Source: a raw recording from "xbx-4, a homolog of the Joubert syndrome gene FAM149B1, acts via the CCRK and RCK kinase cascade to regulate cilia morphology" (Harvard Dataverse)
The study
The authors examine XBX-4, the C. elegans homolog of the Joubert syndrome protein FAM149B1, in sensory cilia of live worms. They compare wild type with dyf-18 mutants, which are mutant for the worm's CCRK kinase.

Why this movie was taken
The collection was made for kymographs and particle velocity measurements of GFP-tagged XBX-4 in AWA, amphid and phasmid cilia. All recordings were deposited, including those filed as not moving or discarded; which group this one belongs to is not stated. It shows the head of a dyf-18(ok200) mutant, imaged at the cilia of the AWA olfactory neuron. Grey is XBX-4::GFP, expressed from a gpa-4-derived AWA promoter (inferred from the file name); dendrites and tissue autofluorescence may also appear. Single plane, one channel (488 nm), 215 frames 0.302 s apart (64.7 s), each the mean of 3 raw frames, which blurs fast events. 512 x 512 px, 0.133 µm per pixel. No stimulus is recorded; age, immobilisation and orientation are unknown. Smoothed, fixed contrast with gamma 0.65, no bleach correction; bright spots may clip. The stack was probably motion-aligned, so shifting black edges and whole-image jumps or rotations can be artefacts.

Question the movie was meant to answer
How is XBX-4::GFP distributed in AWA cilia of a dyf-18 mutant, and does any of the signal move along them; if so, in which direction and how fast?

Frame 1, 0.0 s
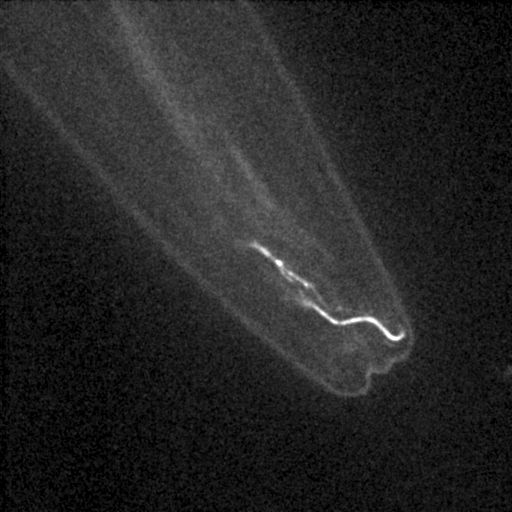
AWA is a paired olfactory neuron whose dendrite ends in a cilium enclosed by the amphid sheath glia. In wild type this cilium branches beyond its transition zone into a tree of fine processes that spread into neighbouring lips [PMC3965213], expanding its odorant-sensing membrane. Intraflagellar transport (IFT) builds it, with kinesin-2 motors carrying cargo toward the tips and dynein returning it, although adult AWA cilia keep their gross shape for up to a day after IFT is switched off [PMC11593760]. DYF-18/CCRK acts upstream of the MAK-type kinase DYF-5 to limit elongation and promote branching in AWA, through IFT and axonemal microtubule stability [PMC9391949]. The movie asks where XBX-4::GFP sits without DYF-18, and whether any of it travels like IFT cargo.

At the start, XBX-4 fills long, thin processes reaching almost to the nose tip, over roughly 25 µm in total. Few side branches are visible, consistent with the known mutant shape. The posterior strand is uneven, with concentrated patches and a short split. The anterior strand is bright and nearly continuous, ending in a hook beside the lips. It starts in a diffuse patch with faint haze trailing posteriorly, which could be the ciliary base and the dendrite end dropping out of focus; the posterior end of the other strand is the alternative. A faint link joins the two strands, so they may be one cilium, though overlap of left and right cilia remains possible. One frame cannot reveal movement.

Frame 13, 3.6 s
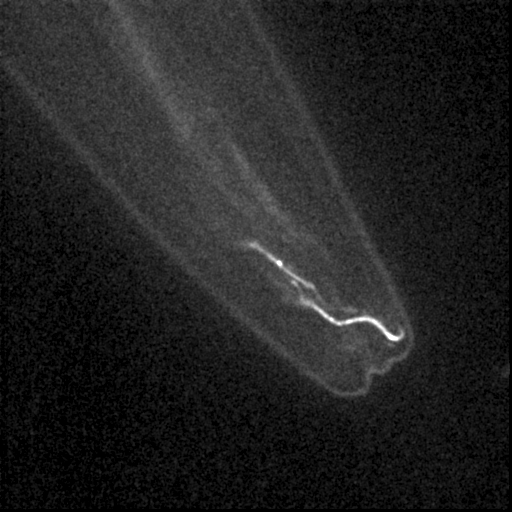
XBX-4 is already moving along several parts of the cilium while one pool stays put. A small side pool lies close to the diffuse patch where the anterior strand begins, then shifts about 2 µm along a fine process toward the bright posterior cluster, at roughly 0.6 µm/s. A dense stretch on the strand behind the cluster meanwhile runs out toward that strand's posterior end, leaving the strand smoother. Such steady progress along a process fits motor-driven transport better than diffusion, or than tilt, which would brighten a stretch all at once.

Within the anterior strand, faint denser patches advance the other way, toward the hook, at about 0.7 to 0.8 µm/s, so its near-uniform filling hides moving cargo. Movement in opposite directions away from the diffuse patch makes that patch a plausible ciliary base. A faint process beside the anterior strand becomes easier to see as a pool of XBX-4 enters it, so it is a second thin branch, or part of the other AWA cilium. The bright cluster holds its position for the full 3.6 s and is therefore probably anchored or an accumulation site.

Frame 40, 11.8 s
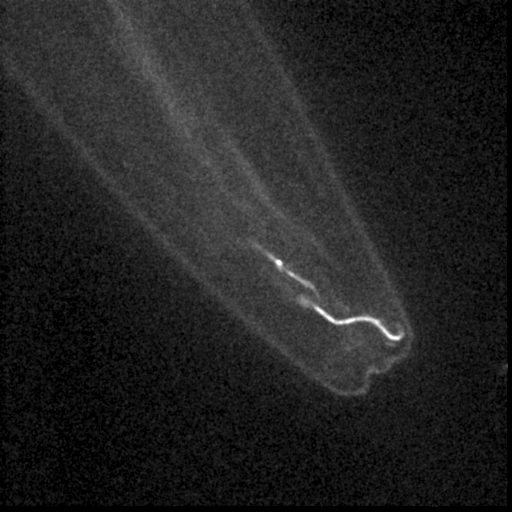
XBX-4 travels along the fine side process in successive pools, from the patch at the anterior strand's start toward the posterior cluster. What looks like one speck holding its place is two pools passing the same spot: the first, already under way, reaches the cluster region by about 8 s, and a second leaves near the patch at about 4 s and closes on the cluster by 11 s. They run at about 0.55 and 0.65 µm/s. Another pool leaves the cluster at about 2.6 s and reaches the strand's posterior end by 8.6 s at 0.6 µm/s. Faster pools, about 1.4 µm/s, cross the main strand toward the cluster near 6 and 11 s.

On the anterior strand the pools go the opposite way, toward the hook, at 0.7 to 0.8 µm/s. If the diffuse patch is the base, both slow flows are outward and probably kinesin-2 driven. In other amphid and phasmid cilia, anterograde IFT runs near 0.75 µm/s where both kinesins act and 1.2 to 1.3 µm/s on OSM-3, while dynein returns cargo at 1.1 to 1.35 µm/s [PMC3112216], so the slow pools do not look retrograde.

The cluster has not moved in nearly 12 s. The strand behind it dims after its pool reaches the end, and the patch at the anterior strand's start dims once its pools have left, so the dimming is largely cargo passing on.

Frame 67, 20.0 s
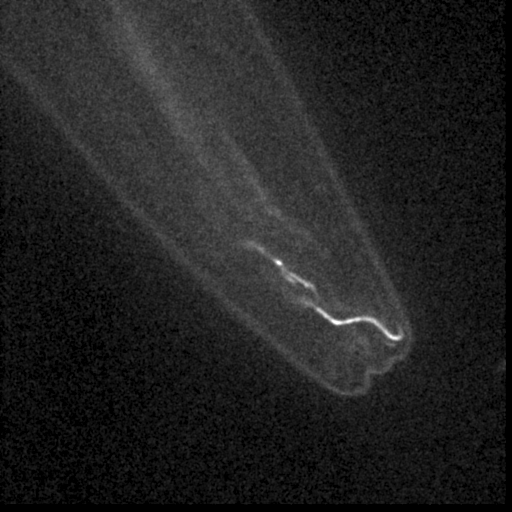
XBX-4 refills the fine side process as a new, broad pool leaves the patch at the anterior strand's start. The process is nearly empty until about 14.5 s. The pool then enters, stands beside the main strand as a thin fork by 17.2 s, and by 20.0 s has most of its signal near the cluster, at about 0.62 µm/s. The patch fades as the pool leaves it, which fits export from a base or staging site.

The two earlier side pools also appear to carry on past the cluster. Pools emerge behind it at 10.3 and 14.1 s, when they would arrive if they had not slowed, and the second reaches the posterior end by 19.6 s. That makes the strand behind the cluster clearer without any change of focus. The side process and posterior strand therefore probably form one track leading backward from the patch. Faster pools at about 1.4 µm/s keep arriving along the main strand, passing its middle near 15.4 and 17.2 s.

The cluster itself stays in place and dims, at least partly through bleaching. In the anterior strand two more pools set out toward the hook, passing the first bend's approach at about 14 and 17.5 s.

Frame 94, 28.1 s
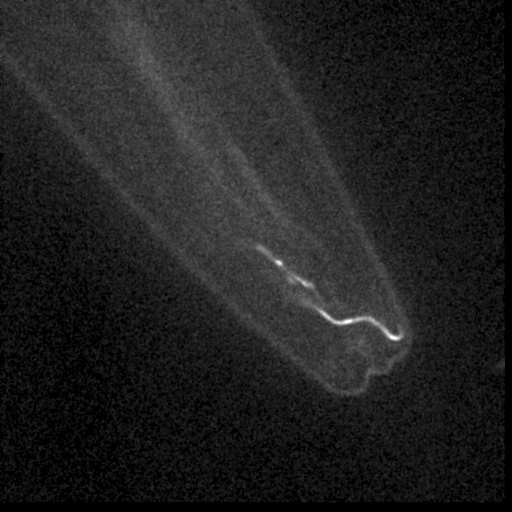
XBX-4 keeps moving by repeated one-way runs, so signal returns to the same sites because new cargo follows old. The pool on the side process reaches the cluster at about 23 s, the cluster brightens by about 10% over its trend, and a pool emerges behind it at 24.6 s and heads for the posterior end at 0.63 µm/s. This pool is why the strand behind the cluster brightens and looks straighter. The side process is then nearly empty until the next pool enters at about 23 s; it lies beside the main strand by 28.1 s, at about 0.55 µm/s.

The bead on the main strand at 21.2 s is one of the clearest fast runs: it appears at the strand's anterior end at about 20 s and reaches the cluster by 23 s, 1.45 µm/s toward the posterior. That matches OSM-3 or dynein speeds in other cilia, so its motor cannot be named without knowing where that strand's base lies.

The cluster keeps its position for 28 s although cargo passes it, supporting a retained local pool. Along the anterior strand, pools keep leaving for the hook at about 0.7 µm/s, one reaching just past the first bend as a denser patch by 28.1 s.

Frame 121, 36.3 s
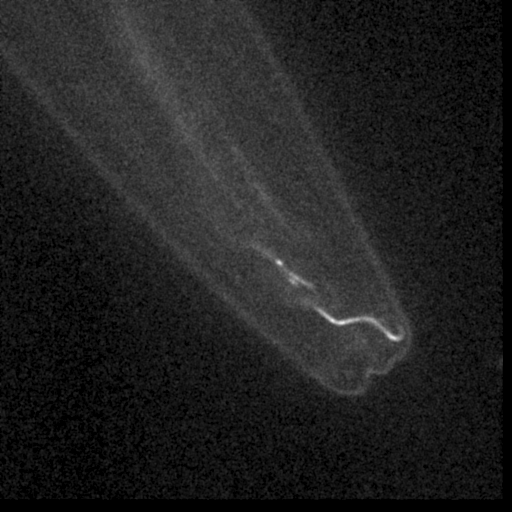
XBX-4 makes another complete entry into the side process. Signal gathers at the patch by the anterior strand's start from about 30 to 32 s, leaves it as a discrete pool, and by 36.3 s lies about 3 µm short of the cluster. It covers about 2.5 µm in 4 s, 0.64 µm/s throughout, the same slow rate as the earlier pools. With the patch as base this is outward, anterograde-like transport; the speed is below that of dynein in other cilia.

The previous pool completes the same route. It reaches the cluster at about 32 s and reappears behind it at 34.6 s, again with no obvious delay, so the cluster does not block the track. On the main strand a broad bright stretch moves to the cluster between about 28 and 32 s at 1.2 µm/s.

The cluster stays put past 36 s. The denser patch that stood just past the anterior bend at 28.1 s advances about 2 µm by 30.5 s, toward the hook, so it is a moving pool and not a fixed uneven spot. A dim pool also runs backward along the thin process beside the anterior strand around 32 s, at about 0.65 µm/s.

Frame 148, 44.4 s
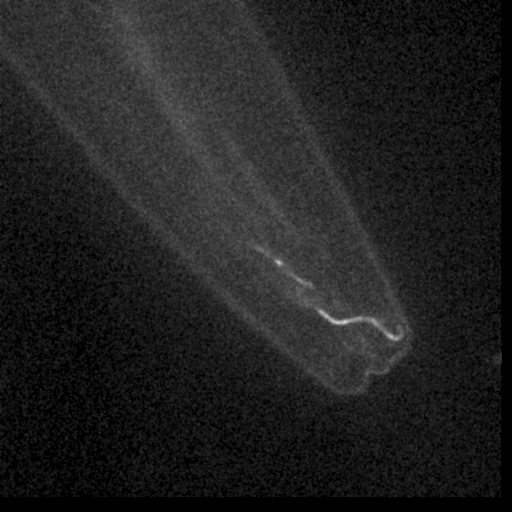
XBX-4 now gives a full route from base region to posterior end. The side pool seen 3 µm from the cluster at 36.3 s runs on at 0.64 µm/s, merges optically with the main strand by 39 s and should reach the cluster at about 41 s. The cluster does brighten, by about 10% over its bleaching trend near 40.5 s, and a pool leaves its far side at 42.1 s at about 0.75 µm/s. The timing fits one pool passing through. Fresh signal collects at the patch by 41.7 s, and by 44.4 s the next pool has started along the side process. Repeated departures, roughly every 9 s, look like successive trains or groups of trains.

In the anterior strand the denser patch at the bend at 37.5 to 39.0 s also travels. It advances to 8.6 µm along the strand by 41.7 s at 0.7 to 0.75 µm/s, and the patch then seen at the bend is the following pool, which passes that same point at about 44.7 s. Cargo here is visible because bleaching has thinned the resident signal.

The posterior cluster remains fixed past 44 s, though at about half its starting brightness.

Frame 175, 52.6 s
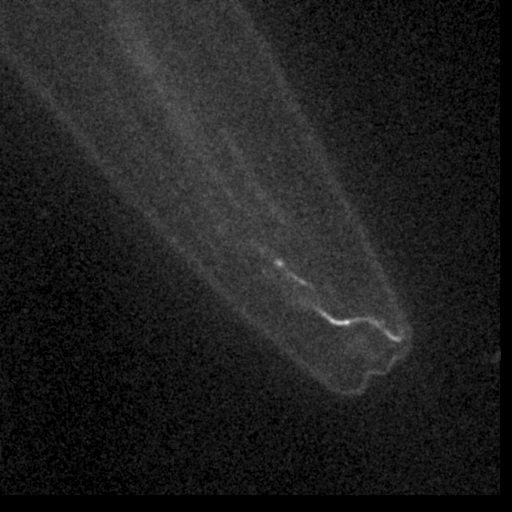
XBX-4 continues along the same one-way routes, with less contrast as the reporter bleaches. The ragged, split look beside the main strand at 46 to 48 s is a diffuse pool crossing the side process: it enters at about 44 s and reaches the cluster at about 51.4 s, at 0.59 µm/s. Behind the cluster, the preceding pool arrives at the posterior end by about 47 s, after which the strand fades because no cargo follows for several seconds. A clear fast pool crosses the main strand between about 48 and 51 s, toward the cluster at 1.45 µm/s.

Within the anterior strand, two more pools head for the hook, passing 3.7 µm along it at about 45.6 and 49.5 s. The second has become the denser patch at the bend at 52.6 s, as expected at 0.7 to 0.75 µm/s, while the stretch beyond is weak because little has recently passed there.

The cluster has kept its position beyond 52 s while successive pools reach or pass it, so it behaves as a resident accumulation. The dimmer hook near the lips lies where the strand leaves the focal plane and bleaches, so it is not evidence of ciliary shortening.

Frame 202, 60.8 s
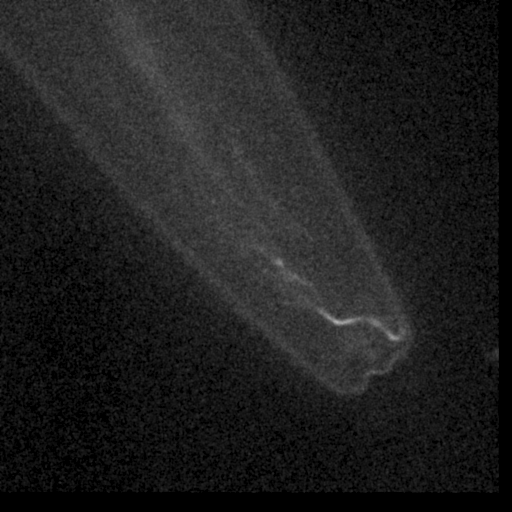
XBX-4 is still transported, though bleaching leaves only the brighter runs followable. The pool that crossed the side process by 51.4 s reappears behind the cluster at about 53.1 s and reaches the posterior end by 58.8 s, at 0.62 µm/s. A fainter pool then crosses the side process around 56 s, giving the ragged look beside the main strand, and one weak fast pool crosses the main strand near 53 s. These repeats keep the direction and rate of earlier runs, which favours ongoing transport over a branch tilting through focus.

The denser patch at the anterior bend does not vanish: it moves along the strand toward the hook and is about 8.6 µm from the strand's start by 55.6 s, so it is a travelling pool. No clear run goes the other way in this strand, but faint returning cargo could be missed.

The posterior cluster keeps its place to 60.8 s at below 40% of its starting brightness. The tissue background loses about a third as well, so bleaching explains much of the decline. The anterior strand keeps its length and its curl near the lips.

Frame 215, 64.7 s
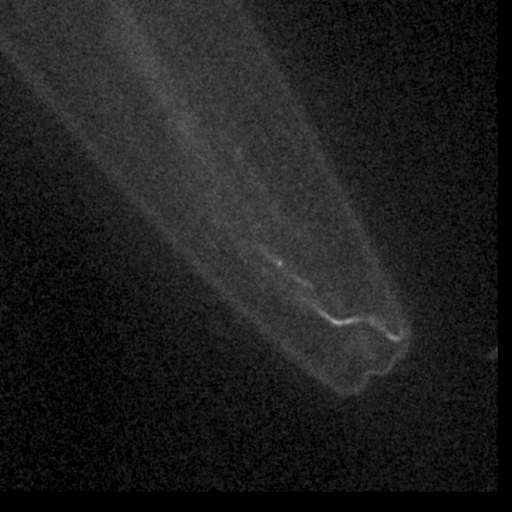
XBX-4 ends the recording spread along the same long, sparsely branched processes, about 25 µm in total, after a minute of sustained transport. In these last 4 s the signal is too bleached to follow a pool with confidence; small changes beside the main strand and behind the cluster stay within noise, so they do not show that transport has stopped. The cluster still holds its place at 64.7 s, which supports anchoring or local exchange at one site while cargo moves by.

Over the whole movie, XBX-4 ran from the patch at the anterior strand's start in two directions: toward the hook at 0.70 to 0.75 µm/s, and backward along the side process, past the cluster and to the posterior end, at 0.6 to 0.7 µm/s. The main strand carried it to the cluster at about 1.4 µm/s. The simplest reading is that the patch is the ciliary base and the slow flows are anterograde IFT, so XBX-4 can still be carried without DYF-18. The base is inferred from the divergence and not marked, and the motor on the fast strand stays open. Without matched wild type here, no speed or one-way bias can be attributed to losing DYF-18.

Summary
AWA detects odorants through a cilium inside the amphid sheath, built by intraflagellar transport (IFT). Losing DYF-18/CCRK elongates this cilium and reduces its branching [PMC9391949]. Here XBX-4 marks a long anterior strand of about 16 µm ending in a hook beside the lips, and a posterior strand of about 10 µm, with a fine side process between them (0.0 s). Much of the XBX-4 travels. Pools leave the diffuse patch at the anterior strand's start about every 9 s, run backward along the side process, pass the posterior cluster and reach the posterior end (for example in at 32.3 s, behind the cluster at 42.1 s, at the end by 47 s). Other pools run forward along the anterior strand toward the hook throughout (for example 35.0 to 41.7 s). The posterior cluster stays at one site from 0.0 to 64.7 s as a resident pool. All signals dim, the cluster to below 40%, mainly through bleaching, so transport can no longer be followed in the last 4 s.

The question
Answered for this worm. XBX-4::GFP fills the AWA cilium, scarcely marks the dendrite, and moves along the cilium in steady tracks. Projected speeds, which are minimum values if a process tilts, are 0.70 to 0.75 µm/s toward the hook on the anterior strand, about 0.6 µm/s backward on the side process, 0.6 to 0.75 µm/s onward to the posterior end, and about 1.4 µm/s toward the cluster on the main strand. A thin process beside the anterior strand carries dim pools backward at about 0.65 µm/s. Slow pools diverge from the diffuse patch, so that is the likely base and they are probably anterograde: in other amphid and phasmid cilia anterograde IFT runs near 0.75 µm/s, then 1.2 to 1.3 µm/s distally, and retrograde at 1.1 to 1.35 µm/s [PMC3112216]. The fast strand could be either. No clear opposite runs appear in any segment, but returning cargo much dimmer than the outgoing pools would be missed. In another dyf-18 worm, XBX-4 on a backward-running process moves at about 1.2 µm/s with fainter runs the other way, so return transport exists in this background. Without matched wild-type measurements, no feature can be attributed to losing DYF-18.

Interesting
First, the cluster stays fixed while cargo passes it without obvious delay: six side pools in succession have a pool emerging on the far side within about 1 s of the expected time. It also sits where the fast main strand meets the slow track (20 to 24.6 s), so it could be a branch point or the tip of a folded-back branch where XBX-4 accumulates. Its stability is clear; its identity is a guess. Photobleaching it, with a tubulin marker, would separate anchoring from exchange.

Second, neighbouring processes carry XBX-4 at about 0.6 and 1.4 µm/s. They may use different kinesin-2 motors, or the fast one may be retrograde, or belong to the other AWA. I am unsure. Imaging OSM-3 and kinesin-II beside XBX-4, with a transition-zone marker such as MKS-5 or NPHP-4, would decide.

Third, the slow track seems to lead backward from the base, as if an overlong branch had nowhere to go at the nose. Confidence is moderate, because the base is inferred from transport. A membrane marker in one AWA, in wild type, dyf-18 and rescued worms, would test it.

